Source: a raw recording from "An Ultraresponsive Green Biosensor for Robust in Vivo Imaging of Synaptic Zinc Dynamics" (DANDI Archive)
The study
Many cortical synapses release zinc with glutamate. The authors express the sensor hpGRISZ by virus in neurons of mouse auditory cortex and test whether it can report sound-evoked synaptic zinc in vivo, by two-photon and wide-field imaging.

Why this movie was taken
It is one of several wide-field recordings, one per mouse, made before and after infusion of the extracellular zinc chelator ZX1 or, in control mice, ACSF. This one is ZX1; male PV-Cre mouse, P62, right auditory cortex. Top row: before infusion (mean of 25 trials); bottom row: after (26 trials, begun 52 min after the top row's ended). Left: hpGRISZ fluorescence (brighter with extracellular zinc), separate contrast per row. Right: dF/F against the 1 s before the sound, shared contrast (mid-grey none, white about +1.2%, black about -1.2%), smoothed, using the middle half of trials at each pixel. Broadband sound (6-64 kHz, 60 or 70 dB pooled, 100 ms) starts at 1.5 s in both rows. 85 frames, 0-8.4 s, about 0.1 s apart (two raw frames averaged). No scale given. Not corrected for bleaching, movement, stray light or blood flow; single trials cannot be seen.

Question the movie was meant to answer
Does fluorescence change around the sound, where and when, and does this differ between the rows?

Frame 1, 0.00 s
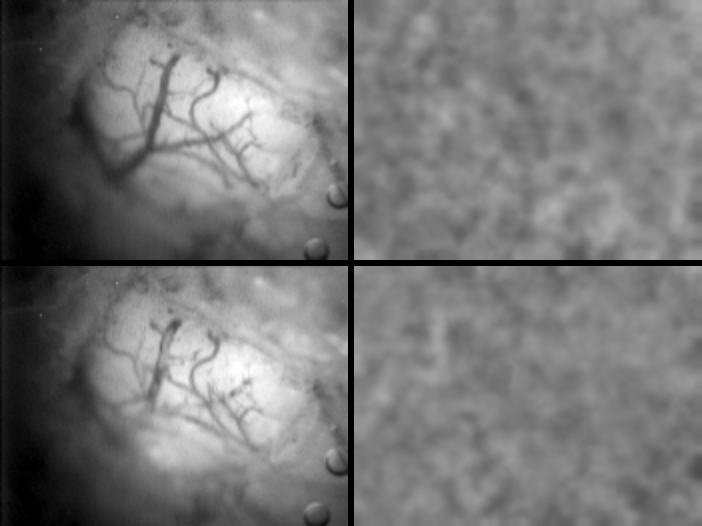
Neurons in this patch of auditory cortex carry hpGRISZ, a sensor that brightens when it binds extracellular zinc. From other work, the transporter ZnT3 loads zinc into vesicles of many cortical glutamatergic terminals. Sound-driven spikes can release it with glutamate, and it then tunes transmission, for instance by inhibiting NMDA receptors. The sound at 1.5 s should test that release. ZX1, which binds zinc quickly in the extracellular space, should weaken any signal that truly comes from zinc.

The cortex is now in its pre-sound state. Before infusion, bright tissue is crossed by a branching tree of surface vessels, dark because haemoglobin absorbs light. Both dF/F maps stay near zero, with faint mottling that probably mixes residual noise with ongoing fluctuations. A weak pale streak after ZX1 lies along the dim rim of the imaged tissue, away from the large vessel, so noise or slight movement at that edge is likelier there than zinc release.

The vessels themselves differ between rows: after infusion the lower trunk and the long side branch are faded or broken up, and tissue beside them looks brighter. Altered blood filling, overlying fluid or a focus change could explain this. Resting zinc cannot be compared, because each row has its own contrast.

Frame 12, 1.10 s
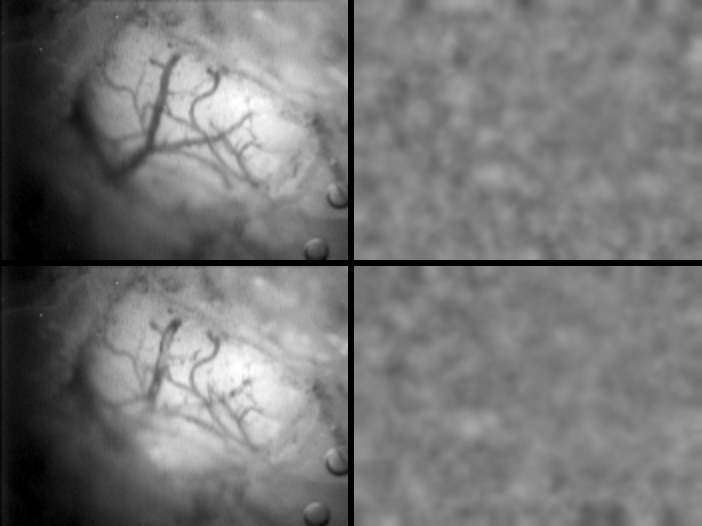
The cortex stays at rest: with the sound still 0.4 s away, neither row shows a lasting or spreading change in hpGRISZ fluorescence. The pale and dark patches in dF/F reshuffle from moment to moment instead of holding to one piece of tissue. This includes the faint pale spots now near the vessel junction in both rows, so they are no evidence of local zinc release. The one exception is small: before infusion, tissue around the ends of the lower side vessels sits about 0.15% high until 0.3 s, then settles, perhaps from slow baseline drift. Spontaneous spiking probably continues and may release some zinc, but averaging trials aligned to the sound would largely cancel activity not locked to it.

The streak along the tissue rim after ZX1 had almost gone by 0.1 s, which fits noise or brief movement better than a slow blood-volume change. The vessel pattern of each row is otherwise stable. Flatness from 0.5 s on is partly built in, because that second is the reference; what it does provide is the flicker level that a sound response must exceed.

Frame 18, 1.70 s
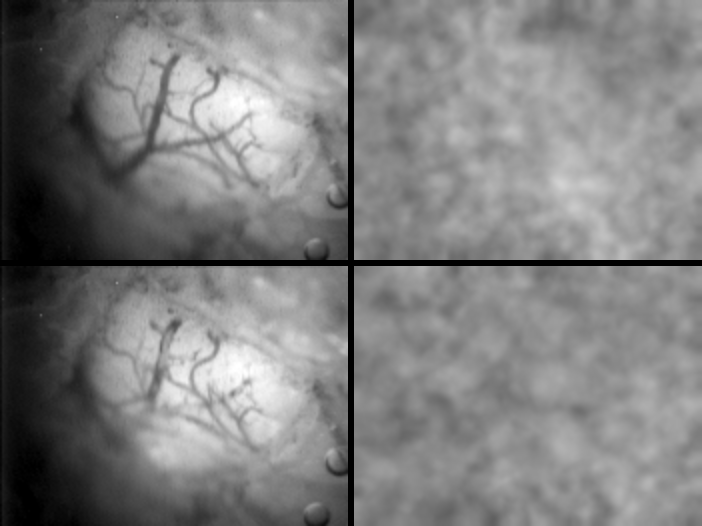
The auditory cortex has probably begun to respond: by 1.7 s, about 0.2 s after sound onset, hpGRISZ fluorescence before infusion has risen across a broad area. It is strongest around the far ends of the lower side vessels, at roughly 0.6%. At 1.6 s any rise was still hard to separate from flicker; now the pale area is wider and more coherent than any pre-sound patch, though it must persist to be convincing.

Sound-driven spikes reach cortex within tens of milliseconds in other work, so zinc released from glutamatergic terminals could bind the sensor this soon. Spread of activity and light scatter would blur it. Activity-linked flavoprotein autofluorescence also appears 0.2-0.3 s after a sound, with blood-flow changes only at about 1.2 s (PMC3714279), so flavoproteins could contribute, as could a pH effect on the sensor or a sound-evoked twitch.

After ZX1, the same tissue rises too, in the same frame, but less: about 0.35%, against single-frame flicker near 0.07% for a patch this size. The rise is diffuse and reaches the window margin beyond the focus, so part of it may not come from zinc at all.

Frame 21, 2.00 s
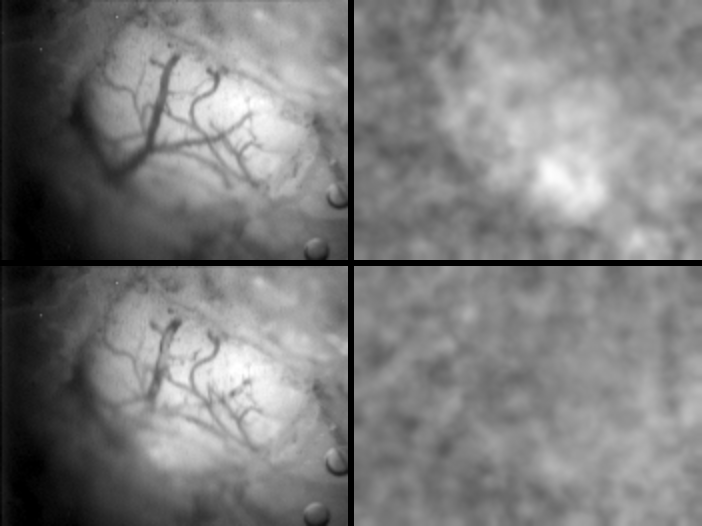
The response in auditory cortex is now convincing before infusion: hpGRISZ fluorescence keeps rising in one place, at the far ends of the lower side vessels. This focus sharpens in each frame from 1.8 s and approaches +1.2% by 2.0 s, within a weaker, broader rise toward the upper vessels. It forms a compact patch rather than vessel outlines, and the vessels stay put, so movement is an unlikely cause.

The sound ended at 1.6 s, so the signal outlasts it. Released zinc probably lingers or continues to be released while the sensor fills, but flavoprotein autofluorescence can also build over this time. The focus may be a strongly driven or zinc-rich auditory field, or simply where sensor expression is best; the frames cannot name it.

After ZX1, the same tissue holds a rise of only 0.2-0.3% and forms no focus. Tissue near the window margin rises by about as much, and does so in both rows. The focal part is therefore what ZX1 removed, which supports extracellular zinc as its source, while a broad part survives and may be independent of zinc. Weaker cortical responsiveness or the altered optical view could also reduce the signal. Chelation can itself do the former: ZX1 lowered principal-neuron calcium responses to 60-80 dB tones (PMC5876454). ACSF mice must test the rest.

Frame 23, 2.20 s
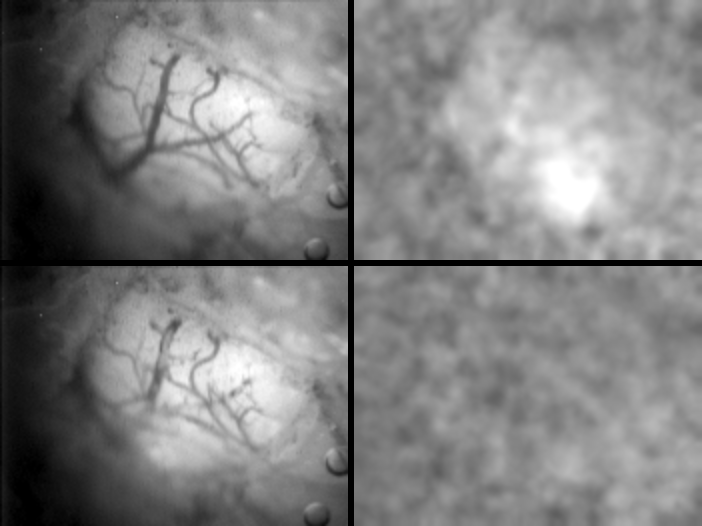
Sensor signal in auditory cortex before infusion is still building 0.6 s after the sound ended. The focus now exceeds +1.2% across its core, so the display clips and hides whether it is still climbing or levelling off. It has filled in over the same tissue rather than travelled, while the weaker rise toward the upper vessels persists. This points to one strongly responding site within a wider activated region.

In other work, most spikes evoked by such a brief sound come early, so the slow build probably reflects zinc accumulating and clearing slowly, gradual sensor binding or late recurrent firing. Flavoprotein autofluorescence has a similar time course, peaking about 0.6 s after sound onset (PMC3714279), and remains possible. Increased blood volume should absorb light and darken the map, so it cannot easily explain this rise; no vessel-shaped darkening is visible yet.

After ZX1, this tissue holds a rise of about 0.3%, roughly a quarter of the pre-infusion level, and tissue toward the window margin rises as much. A residual response is therefore present, but it is not yet concentrated at the focus.

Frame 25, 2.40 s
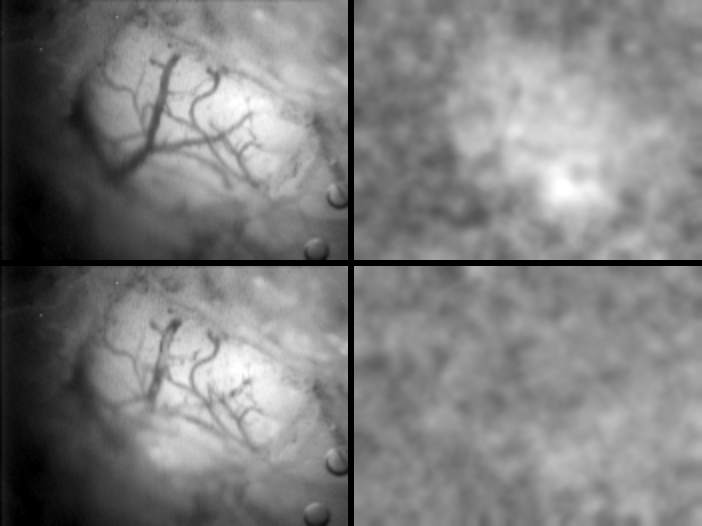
The strongly responding site in auditory cortex has passed its highest point before infusion. Its core was still clipped at 2.3 s, but by 2.4 s, 0.9 s after sound onset, the brightest part has shrunk to a fraction of its area and a paler-grey notch has opened in it. The fall is still small: the focus keeps about 90% of its peak, and the weaker rise toward the upper vessels eases by a similar proportion, so the pattern stays in place.

If the fall continues, zinc is probably being cleared by diffusion and uptake faster than it is released, and leaving the sensor. Alternatively, sound-evoked blood flow may be arriving: more haemoglobin would absorb light, perhaps first where activity was strongest. Fading flavoprotein autofluorescence would look similar.

After ZX1, the residual rise is growing rather than falling. It reaches about 0.4% at the matching site, well above flicker for tissue averaged over that area, and begins to stand out from the paleness toward the window margin. It could come from incompletely chelated zinc or a zinc-independent signal.

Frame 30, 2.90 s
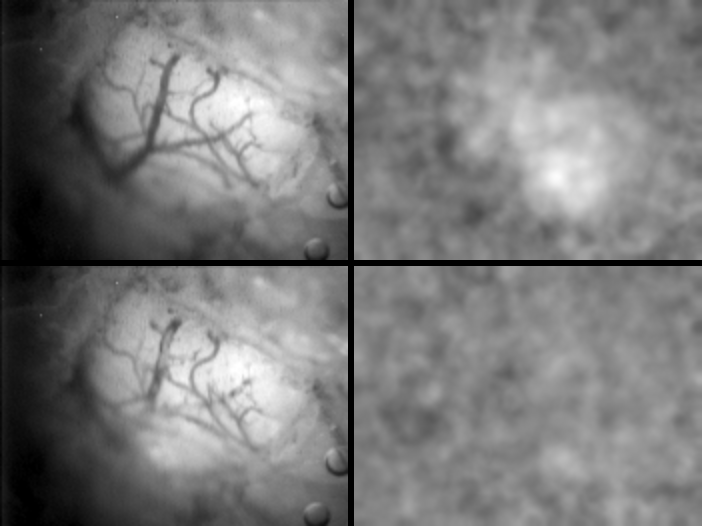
Auditory cortex is holding its response before infusion rather than losing it quickly: 1.4 s after sound onset, the focus is still near +1% with a small brighter core. After the early drop from its peak it levelled off until 2.6 s, then began a slow decline from about 2.7 s. The outermost rise, near the upper vessel ends and toward the window margin, fades more clearly, leaving a patch around the focus and the tissue just beside it.

Such slow decay probably reflects gradual zinc clearance or slow release from the sensor, though lingering flavoprotein autofluorescence fits too. The notch recurs in nearly the same place beside the fine vessel branches, so it is probably not just flicker. Local haemoglobin absorption could cause it; sound-evoked blood-flow signals follow by about 1.2 s in other work (PMC3714279), but no wider darkening follows the vessels.

After ZX1, a weak response is now clear at the matching site. It is largest at 2.7 s, at about 0.55% or roughly half the level before infusion at that moment, and averages about 0.4%. It peaks later than the pre-infusion response and has become a compact patch there, as the paleness toward the margin fades.

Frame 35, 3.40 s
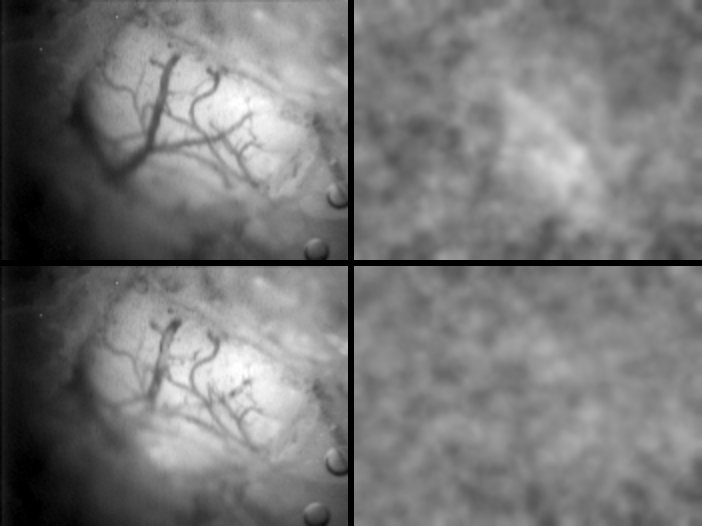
Before infusion, auditory cortex is now clearly losing its response: the focus stayed near +0.9% until about 3.0-3.1 s, then lost its bright core and is down to roughly half its peak by 3.4 s, 1.9 s after sound onset. Zinc is probably being cleared from the extracellular space and leaving the sensor with little new release, although fading flavoprotein autofluorescence would look much the same.

The decline is uneven. The focus has fallen to about 55% of its peak, while tissue just toward the upper vessels keeps nearly three quarters of its own, so the response is flattening into a patch elongated in that direction. Its sharp-edged, band-like outline at 3.4 s belongs to that frame alone. Beyond the focus, tissue near the window margin has already dropped below baseline. Sound-evoked blood flow often follows in this period in other work, so diffuse haemoglobin absorption could be hastening the fall on that side, as could bleaching or stray light, but no vessel-shaped darkening shows.

After ZX1, the weak response holds at about 0.4% until 3.2 s, then falls to about 0.2%. It fades over the same period as the response before infusion.

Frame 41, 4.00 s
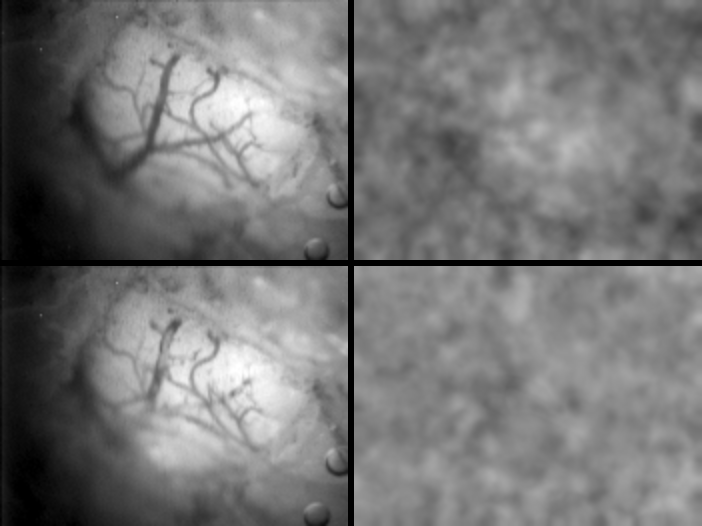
Auditory cortex continues to lose its response before infusion: 2.5 s after sound onset, the old focus has dropped to about 0.2%, a sixth or less of its peak. The brightest remnant, near 0.45%, now lies just toward the upper vessels from it, within a weak, patchy rise. Zinc is probably still being cleared and leaving the sensor, and slowly fading flavoprotein autofluorescence remains an alternative. Neither has to be travelling: the focus may simply have lost more of its signal to a spreading dip on its other side.

That dip is deepest at the window margin beyond the focus, about 0.3% below baseline and growing since about 3.2 s. Tissue around the remnant also often falls slightly below baseline, including a dark patch beside the main vessel junction. Blood-volume absorption, bleaching or stray light could contribute, but no darkening traces the vessel tree.

After ZX1, the weak response at the matching site has faded, from about 0.2% at 3.5-3.7 s to within flicker now. The brief pale spot near the large vessel's upper end is no response.

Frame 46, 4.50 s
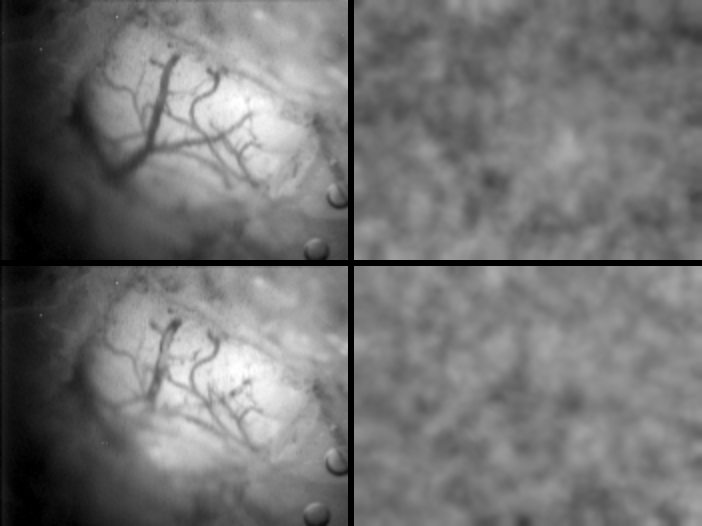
Auditory cortex has nearly returned to its pre-sound level before infusion: 3 s after sound onset, the old focus is at about a tenth of its peak or less, and only a faint pale spot of about 0.2-0.3% remains just beside it, toward the upper vessels. It weakens unevenly, and at 4.3 s it is hard to tell from flicker, but it reappears in the same tissue at 4.4 and 4.5 s. The last zinc is therefore probably clearing there and leaving the sensor, although residual flavoprotein autofluorescence remains possible.

Tissue on the large-vessel side stays slightly below baseline, with its darkest spots shifting between frames, so the earlier patch beside the junction was not a stable local event. The steadier and deeper dip is at the window margin beyond the focus. Neither traces vessels; bleaching, stray light or diffuse blood-volume absorption could cause them, and would make the remaining response look smaller.

After ZX1, the matching tissue shows no lasting rise. A small dark spot is beginning to recur on the broken-up side vessel, possibly from local blood or slight movement.

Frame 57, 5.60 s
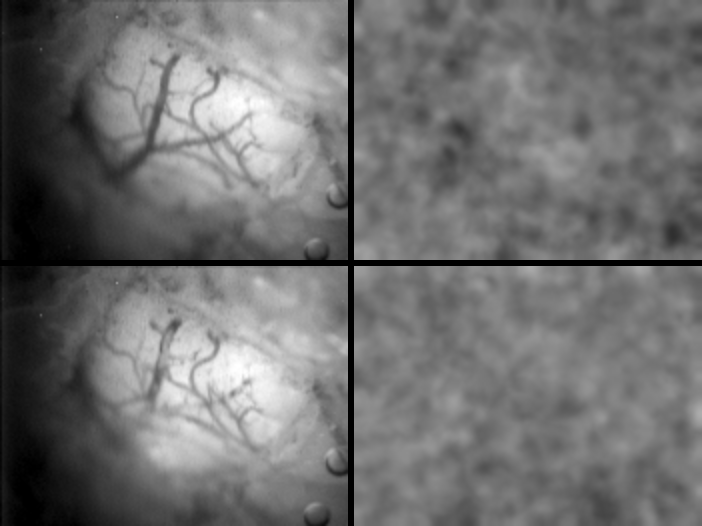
Auditory cortex is essentially back at its pre-sound state before infusion, about 4 s after sound onset. The old focus itself is at baseline; a weak, diffuse paleness of about 0.1% keeps reappearing just beside it, including now, but it scarcely exceeds flicker in single frames. Most zinc has probably been cleared and has left the sensor; any slow tail could equally be residual flavoprotein autofluorescence, or tissue that has simply dipped less than its surroundings.

Much of the surrounding tissue stays slightly below baseline. Across the large vessel from the focus, a vague dark area returns several times from 4.9 s and is deepest now, but it changes shape. The dip at the window margin is steadier and deeper, about 0.4%. Neither follows a vessel, so I would not call this a vascular event or local loss of zinc.

After ZX1, the matching tissue shows no delayed rise, and the map sinks less below baseline. A general dip stronger before infusion could reflect diffuse blood-volume absorption after the response, but bleaching or illumination drift differing between the recordings could do the same.

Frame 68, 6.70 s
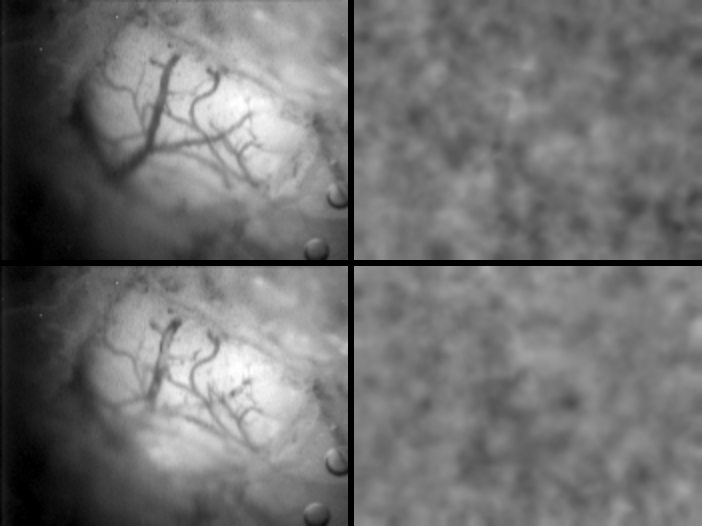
Auditory cortex before infusion has settled, with no second wave of sensor signal up to 5.2 s after sound onset. A very weak, diffuse paleness, about 0.1%, still returns just beside the old focus, including at 6.5 and 6.7 s. It is no longer shrinking, so it looks more like an offset against dimmer surroundings than a tail of zinc still clearing, though lingering zinc or flavoprotein autofluorescence cannot be excluded.

Surrounding tissue remains slightly below baseline. The vague dark area across the large vessel returns until 6.5 s, then weakens, and the window margin beyond the focus stays dark, where stray light or dim signal could matter. Thin pale traces now align with the large vessel, probably from slight movement.

After ZX1, the tissue between the large vessel and the matching site also looks slightly darker at 6.5-6.7 s. The small dark spot on the broken-up side vessel has deepened to about 0.3% since 6.1 s and now holds its place, as local haemoglobin absorption or a slight vessel shift would. These late dips follow a much weaker response than before infusion, so bleaching, drift or blood volume are likelier contributors than a zinc change.

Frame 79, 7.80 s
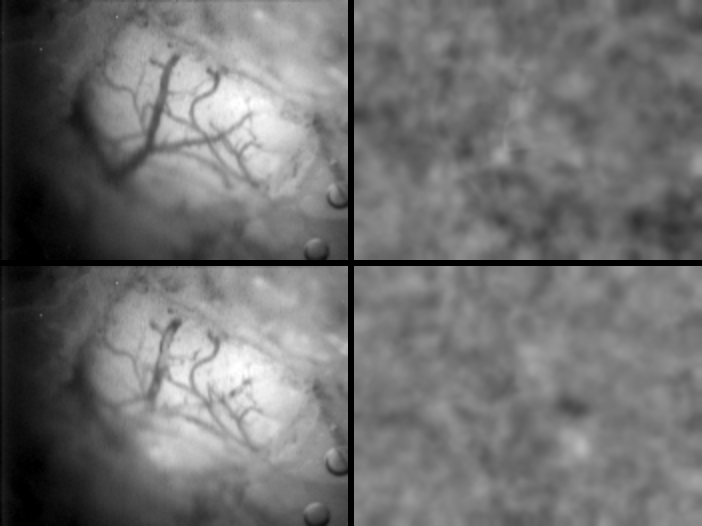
Auditory cortex before infusion stays in its recovered state up to 6.3 s after sound onset. The faint paleness beside the old focus hardly stands out in single frames, although on average that tissue remains about 0.1% above its reference and above its dimmer surroundings. With no decline over the last 2 s, it is poor evidence for zinc still clearing. A pale spot on the long side vessel at 7.1 s lasted only briefly.

The thin pale trace along the large vessel recurs and now reaches toward its junction. A slight shift of the tissue probably exposes one vessel edge, though a small narrowing, with less haemoglobin absorption, would also brighten it. The strongest darkening sits at the window margin, outside the responding tissue, so drift or stray light is likelier than local zinc loss.

After ZX1, a small pale spot near the matching site, beside the persistent dark spot on the side vessel, has come and gone since about 7.4 s and is brightest now. It is much smaller than the earlier response and starts about 6 s after the sound, so it is no evidence of delayed zinc release; a slight vessel shift, which would pair a bright with a dark edge, is likelier.

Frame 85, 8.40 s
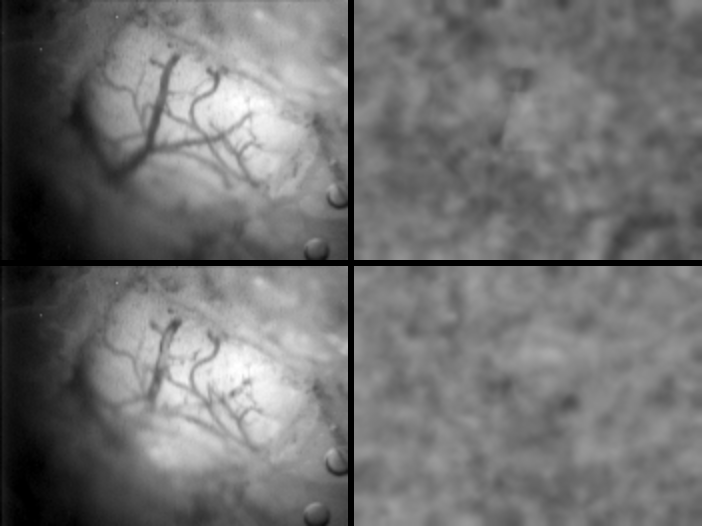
Auditory cortex before infusion ends the recording in its recovered state, 6.9 s after sound onset, with no late rise at the old focus. A pale band at 8.3 s roughly followed the oblique side vessel but lasted one frame. Sharp pale and dark edges now line the large vessel, so slight movement is likelier than zinc release. Darkening still favours the window margin beyond the focus.

After ZX1, the pale spot near the matching site held until about 8.1 s and then faded. The dark spot on the broken-up side vessel persists at about 0.3% below baseline, probably from local blood or a slight vessel shift.

Overall, sound evoked a rise that peaked within about 1 s at one site and decayed over several seconds. After ZX1 a response remained at that site, about a third as large over the 2-3 s period, and slower to peak. That fits synaptic zinc being released, largely chelated in the second session and otherwise cleared slowly, with the remainder either unchelated zinc or a zinc-independent signal. One mouse, recorded in a fixed order with changed optics, cannot exclude fading responsiveness; the ACSF controls must.

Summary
Many cortical glutamatergic terminals load zinc into vesicles through ZnT3, and spikes can release it with glutamate to tune nearby receptors. Here hpGRISZ on auditory cortex neurons reports extracellular zinc. Before infusion, the cortex showed little beyond flicker until the sound at 1.5 s. By 1.7 s fluorescence had risen broadly, and by 2.0 s a compact focus at the far ends of the lower side vessels stood out. It exceeded the +1.2% display limit at about 2.1-2.3 s, stayed near +0.9% until about 3.1 s, halved by 3.4-3.5 s and had nearly gone by 4.5 s. It grew in place and then faded fastest at its core, leaving a weak remnant just toward the upper vessels. That fits zinc accumulating, then clearing and leaving the sensor, although flavoprotein autofluorescence could contribute. From about 3.2 s, tissue at the window margin, and from about 4 s much of the surroundings, lay below baseline, probably from bleaching, drift, stray light or diffuse blood volume. After ZX1, the same site still responded, but weakly: about 0.3% from 1.7 s, at most about 0.55% at 2.7 s, and back within flicker by about 4 s.

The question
Yes, fluorescence changes after the sound, and the rows differ strongly in size. Before infusion, a focus within a wider, weaker rise appears at 1.7 s, is convincing by 2.0 s, peaks within about 1 s of onset and persists at 3.4 s; by 4.5 s little is left. After ZX1, a rise starts at the same time, but over 2-3 s it averages 0.37% against 1.09%, about a third. The movie answers where, when and whether the rows differ for this mouse, but only partly shows that zinc is the cause. Order was fixed, the surface vessels looked different after infusion, and responsiveness could have fallen; ZX1 itself lowers principal-neuron responses to 60-80 dB tones (PMC5876454). Companion recordings help a little. In two other ZX1 mice the response fell to roughly a fifth to a quarter. In one ACSF mouse with a measurable response it also weakened, but only to about two thirds, and peaked later; a second ACSF mouse was dominated by vessel-edge signals. Some decline therefore needs no chelator.

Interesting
1. The response has a compact focus within a weaker field. The focus could be a strongly driven or zinc-rich auditory area, or simply have better sensor expression. The pattern is clear, its cause unknown. Pure-tone mapping, calcium imaging and expression and ZnT3 maps in the same mouse would test this.

2. A 100 ms sound produced a signal lasting about 3 s. Zinc may linger, or the sensor may release it slowly; flavoproteins could also add to it, though they peak about 0.6 s after a sound in other work (PMC3714279). The duration is fairly certain, the cause is not. A zinc-insensitive sensor variant, ZnT3 knockout mice and measured sensor off-rates would separate these.

3. ZX1 removed most of the focal response but not all of it. At first what remained was diffuse, and tissue near the window margin rose by about 0.3% in both rows, as a zinc-independent signal would. From 2.4 to 3.2 s the remainder was concentrated at the original focus and peaked later than before infusion. The residual response is clear; whether it is unchelated zinc, autofluorescence or both is unknown. ZX1 dose steps, ZX1 in ZnT3 knockouts and sensor-free cortex would test it.

